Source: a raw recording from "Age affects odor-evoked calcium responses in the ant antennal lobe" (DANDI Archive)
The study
The authors image calcium in the antennal lobe of living clonal raider ants (Ooceraea biroi) given five general odorants or two alarm pheromones at 3% or 48%, or the paraffin oil solvent, and ask whether odour coding differs between ants about two weeks old (nurse-like) and two months old (forager-like).

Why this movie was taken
It is one of many recordings in that comparison, not chosen for what it shows, and may be uneventful. A 60-day-old worker gets 48% 4-methyl-3-heptanol (alarm pheromone), triggered from 2.4 to 7.4 s. GCaMP6s in Orco-positive olfactory sensory neurons reports calcium in their axons in the glomeruli. Right antennal lobe, two-photon; up lateral, right anterior, though the picture may be rotated or mirrored. Top row: mean of 4 planes 25-70 µm deep; bottom: 4 planes 85-130 µm deep; other glomeruli are missed. Left: fluorescence, contrast set per row. Right: dF/F against the first 3 volumes (dark grey none, brighter a rise, black a fall). 40 volumes, 1.21 s apart, 0 to 47.18 s; 0.385 µm per pixel. Aligned in x and y only: depth shifts can cause flicker or bright and dark mottling, and bleaching slow dimming.

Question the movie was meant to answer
Does calcium in the glomeruli change around the odour, and if so where, when and for how long?

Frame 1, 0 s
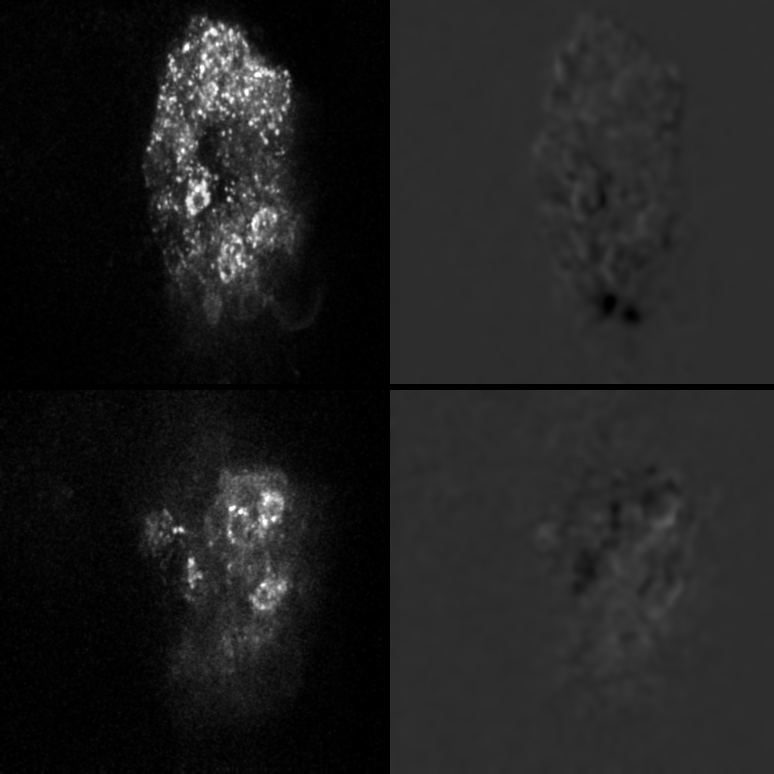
The axons of Orco-positive olfactory sensory neurons enter the antennal lobe from the antenna and end in glomeruli. In insects generally, axons carrying the same receptor converge on one glomerulus, where they excite projection neurons and local interneurons. Clonal raider ants have roughly 500 glomeruli, and earlier imaging found that alarm pheromones activate only a few of them. Odour binding opens Orco-receptor channels on antennal dendrites; the resulting spikes admit calcium at the axon terminals, which GCaMP6s reports. The experiment asks which terminals an older worker recruits for strong 4-methyl-3-heptanol.

The lobe is now at rest, 2.4 s before the odour trigger. Resting GCaMP6s shows densely packed punctate terminals in the shallow lateral lobe, and several glomeruli as bright rims around dimmer cores, as expected if sensory axons end mainly in the glomerular shell. Fewer glomeruli stand out in the deeper slab. Resting brightness reflects axon density and indicator level as well as calcium.

Most of the lobe sits near baseline, but two neighbouring spots at the medial end of the shallow slab are dark. Because this volume is part of its own baseline, these terminals must be brighter in one or both of the next two volumes. That could be spontaneous activity or a depth shift, and it could bias later dF/F there.

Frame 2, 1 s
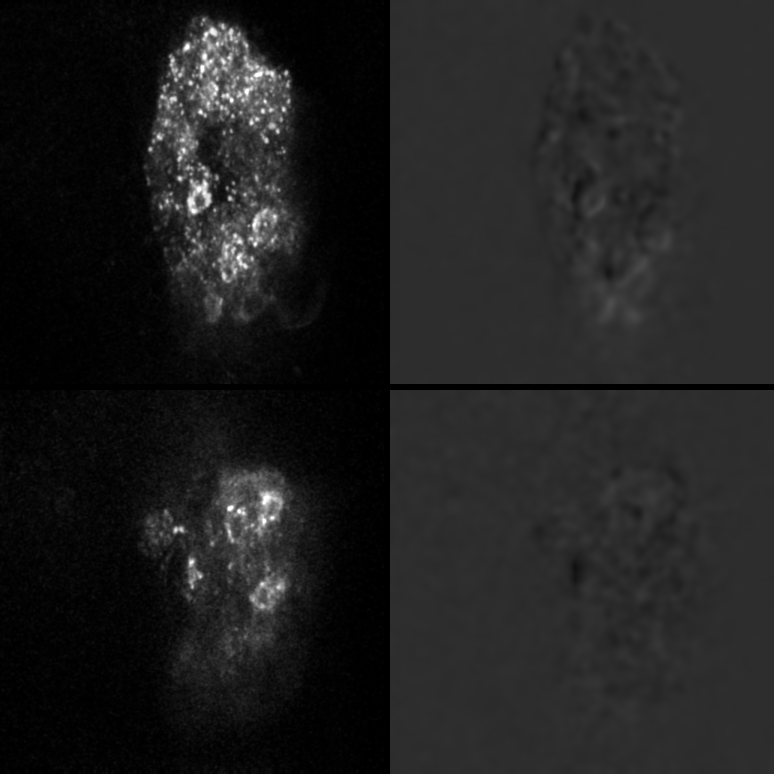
The sensory axons remain at rest, still before the odour trigger, and most terminals hold steady calcium in both slabs. The exception is the medial end of the shallow slab, where the two spots that were dark now sit slightly above baseline. In the resting signal, two small glomeruli there show clearer rims than before.

This fits the earlier inference that the first volume was low for these terminals. Spontaneous spiking in the receptor neurons feeding these two glomeruli could raise calcium this quickly. A small depth shift is at least as likely: the neighbouring larger glomerulus changes from a ring toward scattered puncta, as if a slightly different level of its axonal shell were being sampled, and weak light and dark edges flank other rims. With no odour delivered yet, the rise cannot be counted as a pheromone response. It marks these glomeruli as having an unstable baseline, so any later change there needs to be larger or longer-lasting than this.

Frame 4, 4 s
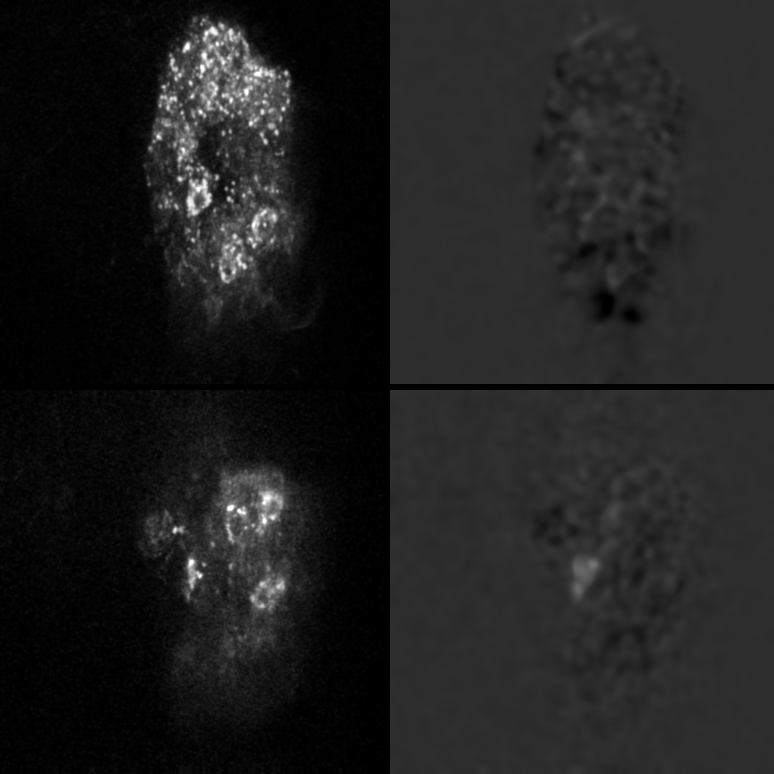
The first candidate odour response is in the deep slab, where the sensory axons of one small glomerulus on the posterior side gain calcium. Its terminals were slightly below baseline at 1 s, rose by roughly 16% over their pre-odour level in the volume that begins at about the trigger, and stand about 24% above it now, while most of the slab stays flat. Such confinement is what a narrowly tuned receptor type would produce, with pheromone-driven spikes opening calcium channels at its terminals. Each volume takes 1.2 s to collect, so that first rise could lie up to about a second after the trigger; in another ant, Camponotus fellah, projection-neuron calcium can peak 200-400 ms after odour onset (PMC2841603). A prompt odour response is therefore plausible, although spontaneous firing cannot be excluded from one trial. Because the first rising volume belongs to the baseline, dF/F understates the rise.

In the shallow slab, the two unstable medial glomeruli have dropped back below baseline and their rims have faded. Inhibition by the odour is possible, but they were also dark at 0 s, and light and dark mottling across the slab favours a depth shift.

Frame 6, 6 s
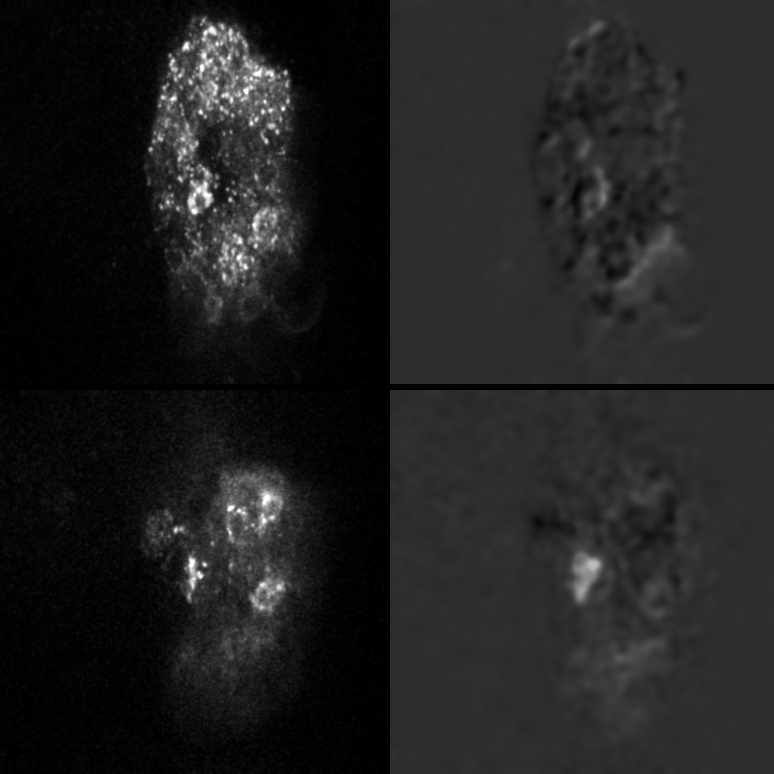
The sensory axons of the small posterior glomerulus in the deep slab keep accumulating calcium while the odour is on. Their dF/F rises in each volume, from moderate at 4 s to the strongest signal in either slab now, roughly double its 4 s value. This steady climb contrasts with the mottling elsewhere and strengthens the case for a pheromone response. Sustained receptor-neuron firing probably brings calcium in faster than the terminals clear it, with slow GCaMP6s kinetics smoothing the rise.

The two medial shallow glomeruli returned to about baseline at 5 s and are slightly dark again now, so the earlier suggestion of odour inhibition looks unlikely. Paired light and dark edges around the bright posterior shallow glomerulus, a new bright band at the anteromedial margin and a diffuse rise in the medial deep lobe, all in this one volume, suggest that the tissue shifted. The dim glomerulus lateral to the responder stays below baseline; presynaptic inhibition could lower its calcium, but the same movement could too.

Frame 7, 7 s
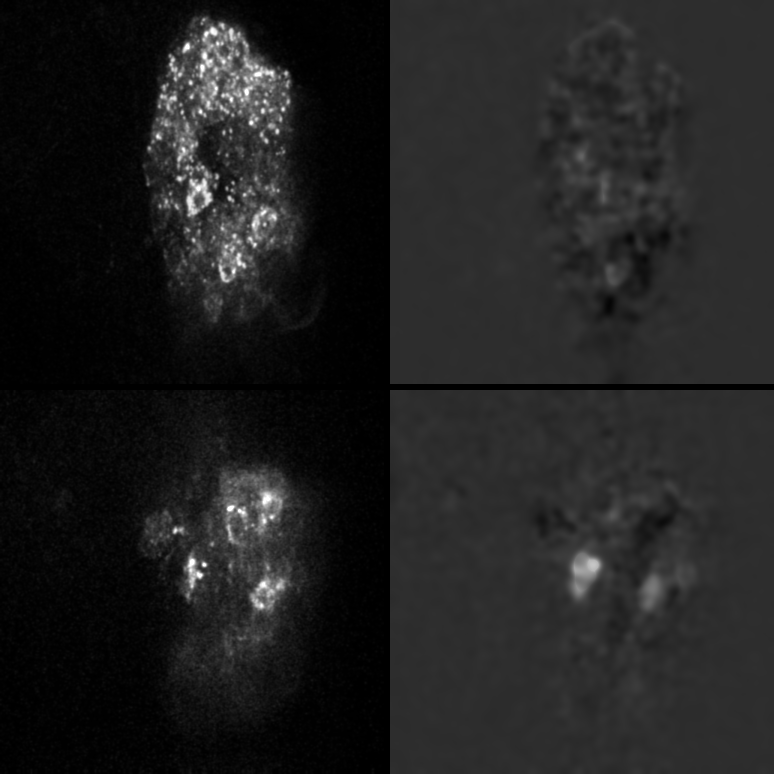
The sensory axons of the small posterior glomerulus in the deep slab hold their high calcium as the odour pulse reaches its end. Their dF/F is about as strong as at 6 s, so the climb has slowed toward a plateau, probably because calcium entry and clearance are now nearly balanced, although receptor adaptation could also limit the rise.

A second response appears to start in the deep slab, some 4 s after the first. The bright anterior glomerulus had only a faint rise at 6 s; its posterior part now shows a moderate one, and a weaker rise accompanies it just beyond its anterior edge. A later start could mean a less sensitive receptor type or slower arrival of pheromone at its sensilla. The tissue has moved again: in the shallow slab the anteromedial band has gone, and a medial glomerulus has changed from scattered puncta to a clear ring beside darkened neighbours. Yet in a second recording of the same odour in this ant the same two sites start rising at the same time after the trigger, which makes movement an unlikely sole cause. The posterior glomerulus stayed bright through this shift, which strengthens its case as a true calcium signal.

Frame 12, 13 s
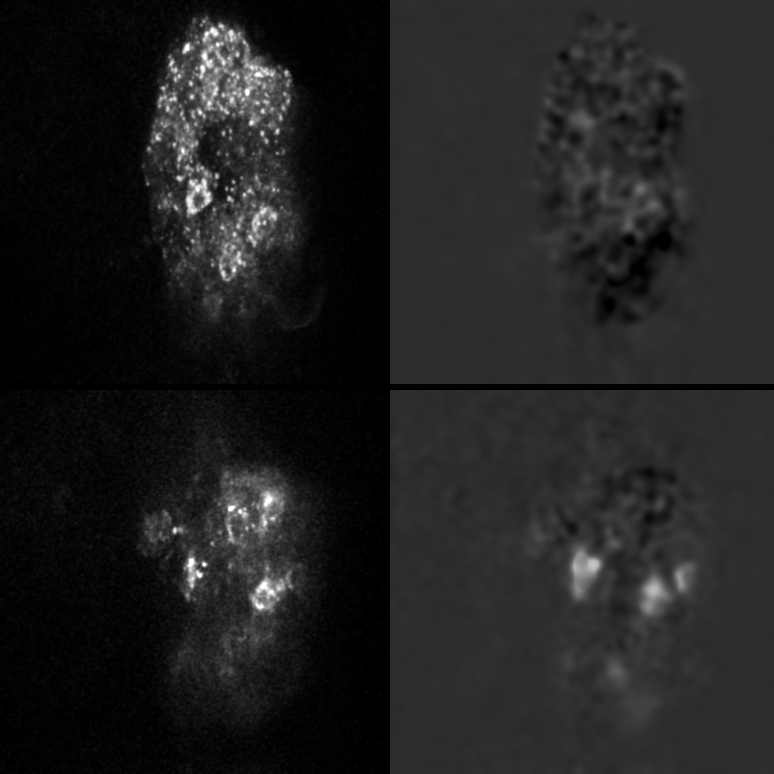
The sensory axons in the deep slab keep their calcium high for more than 5 s after the odour trigger ended. The small posterior glomerulus holds its plateau, while the anterior glomerulus, only moderate at 7 s, climbs to nearly the same level. The spot at its anterior edge strengthens with it, and there the resting signal now shows thin branching fibres that were too dim to see before the odour. They are probably receptor axons running to the anterior glomerulus, made visible by their own calcium, although a small third glomerulus is possible. Persistence through several volumes supports the anterior rise as a response; its fuller rim is what calcium loading of the terminals should look like, though slow depth drift could add to it.

Slow GCaMP6s decay could prolong a signal but would not by itself explain a continued climb. Calcium is probably still entering, through lingering pheromone or receptor-neuron firing that outlasts the pulse.

The dim glomerulus lateral to the posterior responder returns to about baseline, leaving little support for presynaptic inhibition there. The shallow medial glomeruli flip between bright and dark, ending dark at 13 s, and the anteromedial shallow region darkens gradually from about 10 s as its outlines change; both fit movement better than odour inhibition. A faint rise farther medially in the deep slab remains unproven.

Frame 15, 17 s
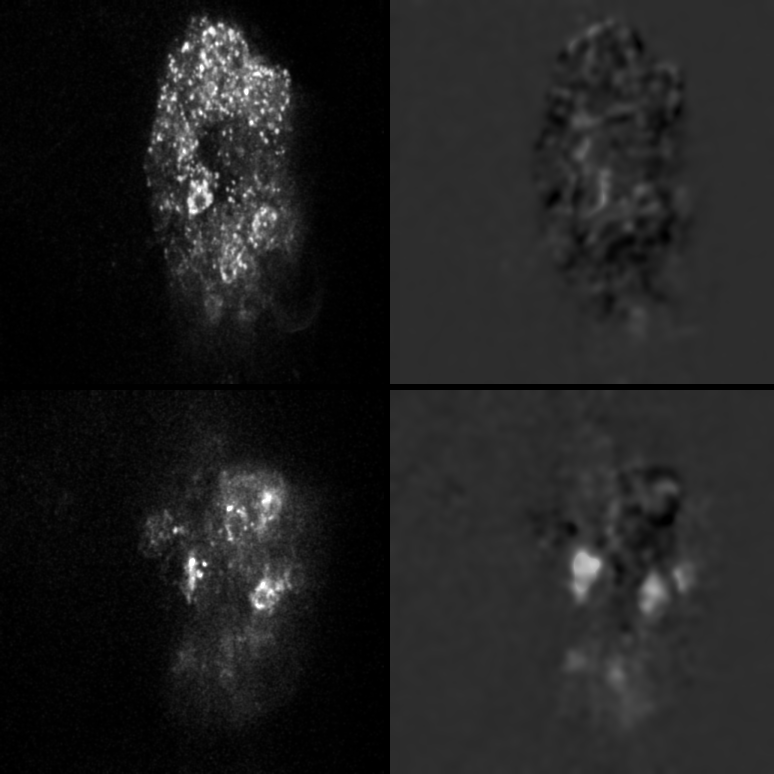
The sensory axons of the posterior and anterior responders in the deep slab still hold high calcium more than 9 s after the trigger ended. The posterior glomerulus steps up at 17 s and is more evenly filled than at 13 s, whereas the anterior one slips to about four fifths of its 13 s level. Slow GCaMP6s decay alone should have let both signals fall much further by now, so continued receptor-neuron firing, probably driven by pheromone lingering in the air or on the antenna, remains the better explanation.

The spot at the anterior edge weakens after 15 s, in step with the anterior glomerulus. Falling together suits axons and terminals of one receptor population sharing their firing, though a small depth shift across both could also dim them.

Farther medially, the faint rise comes and goes, and a second weak patch has emerged posterior to it. They brighten in the same volume as the posterior glomerulus steps up, so a depth shift may contribute to all three; the patches themselves are too dim and diffuse to count as recruited axons. The shallow medial terminals still flicker, with no sustained response.

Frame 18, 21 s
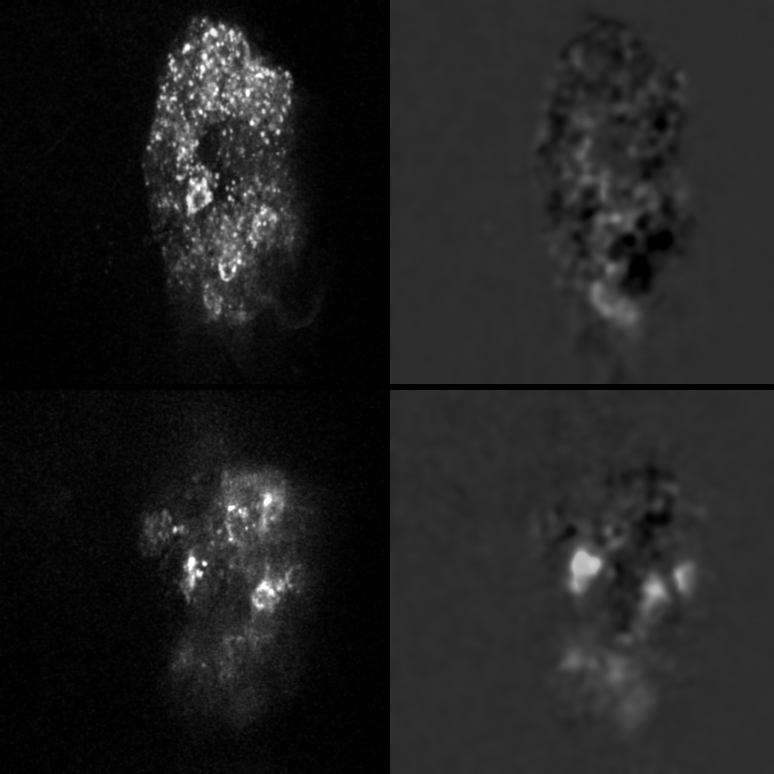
The sensory axons of the deep posterior glomerulus reach their highest calcium of the recording so far, more than 13 s after the trigger ended. This again favours continued receptor-neuron firing, probably driven by lingering pheromone, over slow indicator decay alone. The deep medial patches peak in the same volume, so movement may supply part of the last increment.

The anterior glomerulus stays close to its 17 s level, while the axon-like fibres at its anterior edge brighten again. The two sites therefore both remain active, and their small differences are of the size that a depth shift through terminals and fibres could produce.

In the shallow slab, two small medial glomeruli brighten from 19 s as their neighbours darken. One neighbour turns from puncta into a clear ring, much as at 7 s, so movement explains this better than late excitation paired with inhibition. The deep medial patches fade at 18 s and return, so they remain doubtful responses.

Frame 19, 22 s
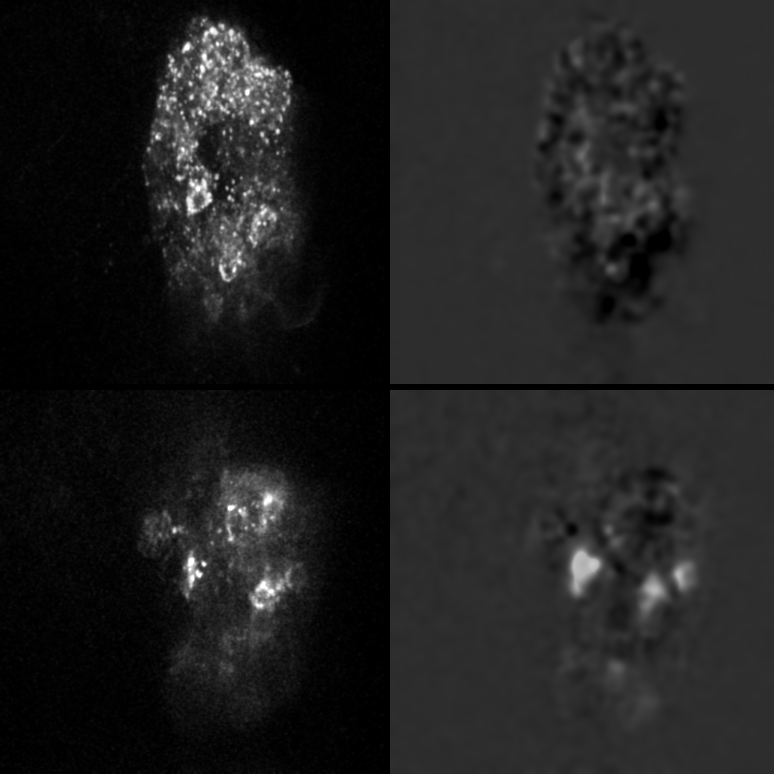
The sensory axons of the deep posterior glomerulus hold their high calcium about 15 s after the trigger ended, and the anterior glomerulus and the fibres at its edge also stay raised.

The medial terminals behave differently. The two small shallow glomeruli that had brightened since 19 s fall to or below baseline within one volume, losing their rims in the resting signal, and the deep medial patches fade with them. Calcium clearance reported by slow GCaMP6s would be expected to leave a tail rather than drop below baseline this fast. A simultaneous loss in both slabs is better explained by the medial lobe shifting in depth, although abrupt silencing cannot be strictly excluded. This further weakens the deep medial patches as late-recruited axons. The lasting response remains confined to the posterior and anterior sites, consistent with sparse coding of this pheromone.

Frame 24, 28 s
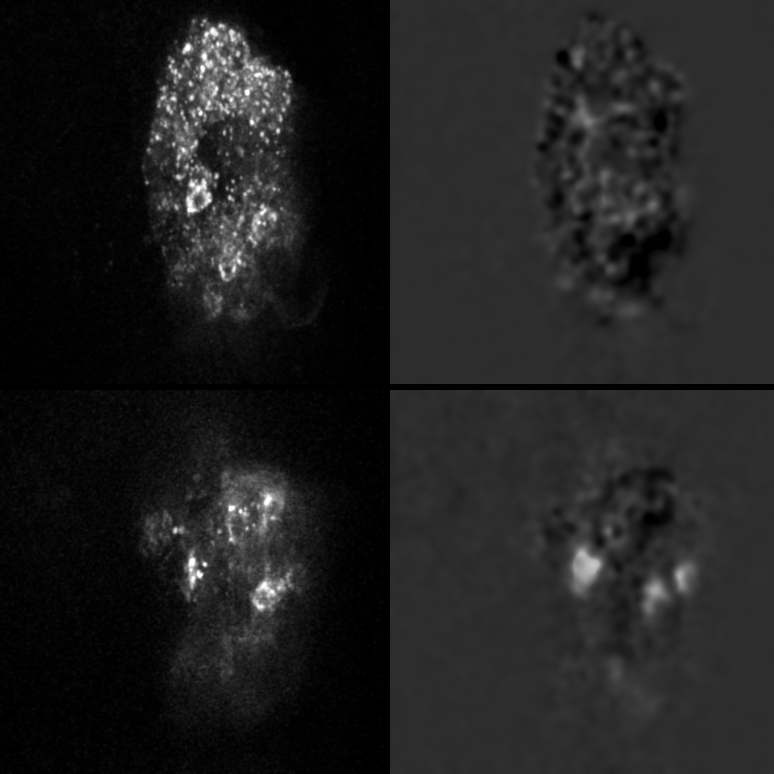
The sensory axons of the deep posterior glomerulus may be starting to lose calcium about 20 s after the trigger ended. Their dF/F softens gradually and the strong area shrinks slightly from 22 to 28 s, though the core stays well above baseline. The anterior glomerulus also weakens, while the spot at the anterior edge changes little. If this continues, receptor-neuron firing is probably subsiding as pheromone clears or the receptors adapt, letting terminals pump out calcium faster than it enters. The decline is slow for GCaMP6s decay alone, so some firing probably persists. Bleaching or a depth change could produce a drop this small.

The deep medial patches fade further, again without the stability of the main responders. In the shallow slab, two small glomeruli at the medial end regain their rims and go from dark to slightly bright between 27 and 28 s. They have reversed like this since before the odour, so movement remains the likelier cause.

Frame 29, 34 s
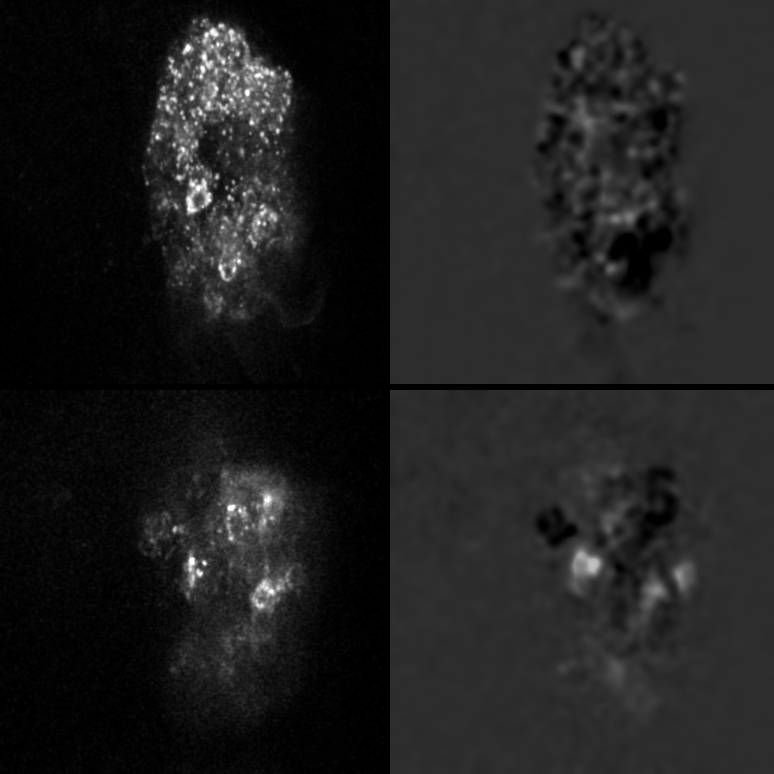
The sensory axons of the deep responders are now losing calcium, which supports the decline suspected at 28 s. The posterior glomerulus dims gradually over most of its area, leaving a small strong spot on its anterior side, and the anterior glomerulus and its edge spot weaken too. Receptor-neuron firing is probably subsiding as lingering pheromone clears or the receptors adapt, so clearance overtakes entry. All three stay above baseline more than 26 s after the trigger ended. The uneven fading suggests depth drift contributes.

The dim glomerulus lateral to the posterior responder falls steadily from near baseline at 30 s to clearly below it. Reduced spontaneous firing or presynaptic inhibition could do this, but inhibition driven by the responders should be strongest earlier, at their peak. Depth drift is at least as likely. The medial shallow glomeruli darken at 29 s and brighten again at 34 s, repeating their movement-like flicker.

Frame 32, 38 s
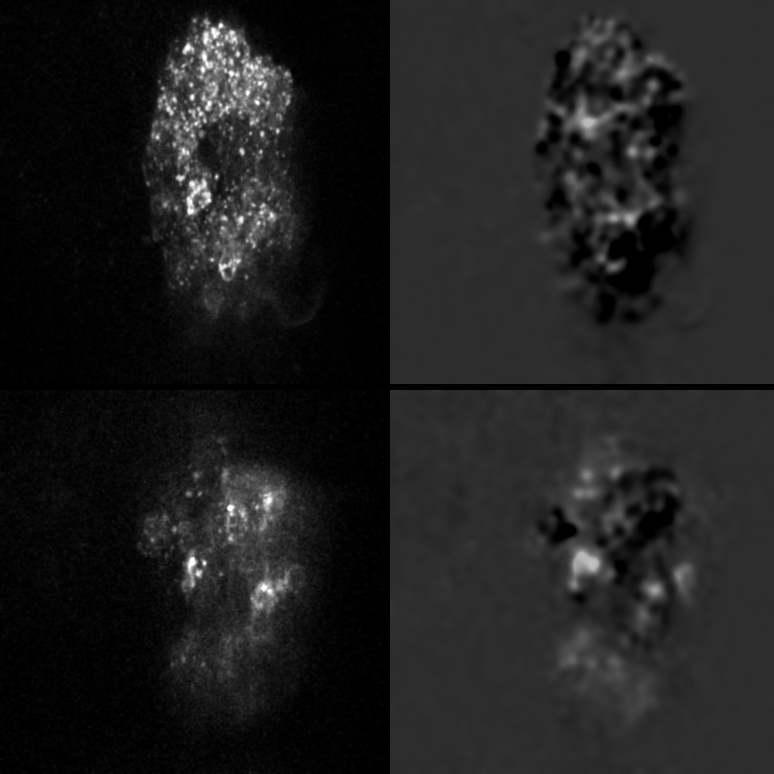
The sensory axons of the deep posterior responder still hold calcium well above baseline about 30 s after the trigger ended, so the decline noted at 34 s has not continued smoothly. Its strong signal has spread back across more of the glomerulus, now with a dark medial edge. The anterior glomerulus shrinks to a compact spot, and the edge spot weakens by 38 s. Some receptor-neuron firing probably persists, but the changing shapes make its rate of decline hard to judge.

A depth shift probably dominates this interval. Bright and dark mottling grows across the whole shallow slab, and a ring-like glomerulus in its anteromedial part breaks into puncta. Meanwhile the lateral deep slab gains puncta resembling the terminals above it, as if more superficial tissue had entered that slab. These new lateral spots, and the diffuse medial rise, are therefore poor evidence for late-recruited axons. The dim glomerulus lateral to the posterior responder stays dark, which equally cannot be taken as inhibition.

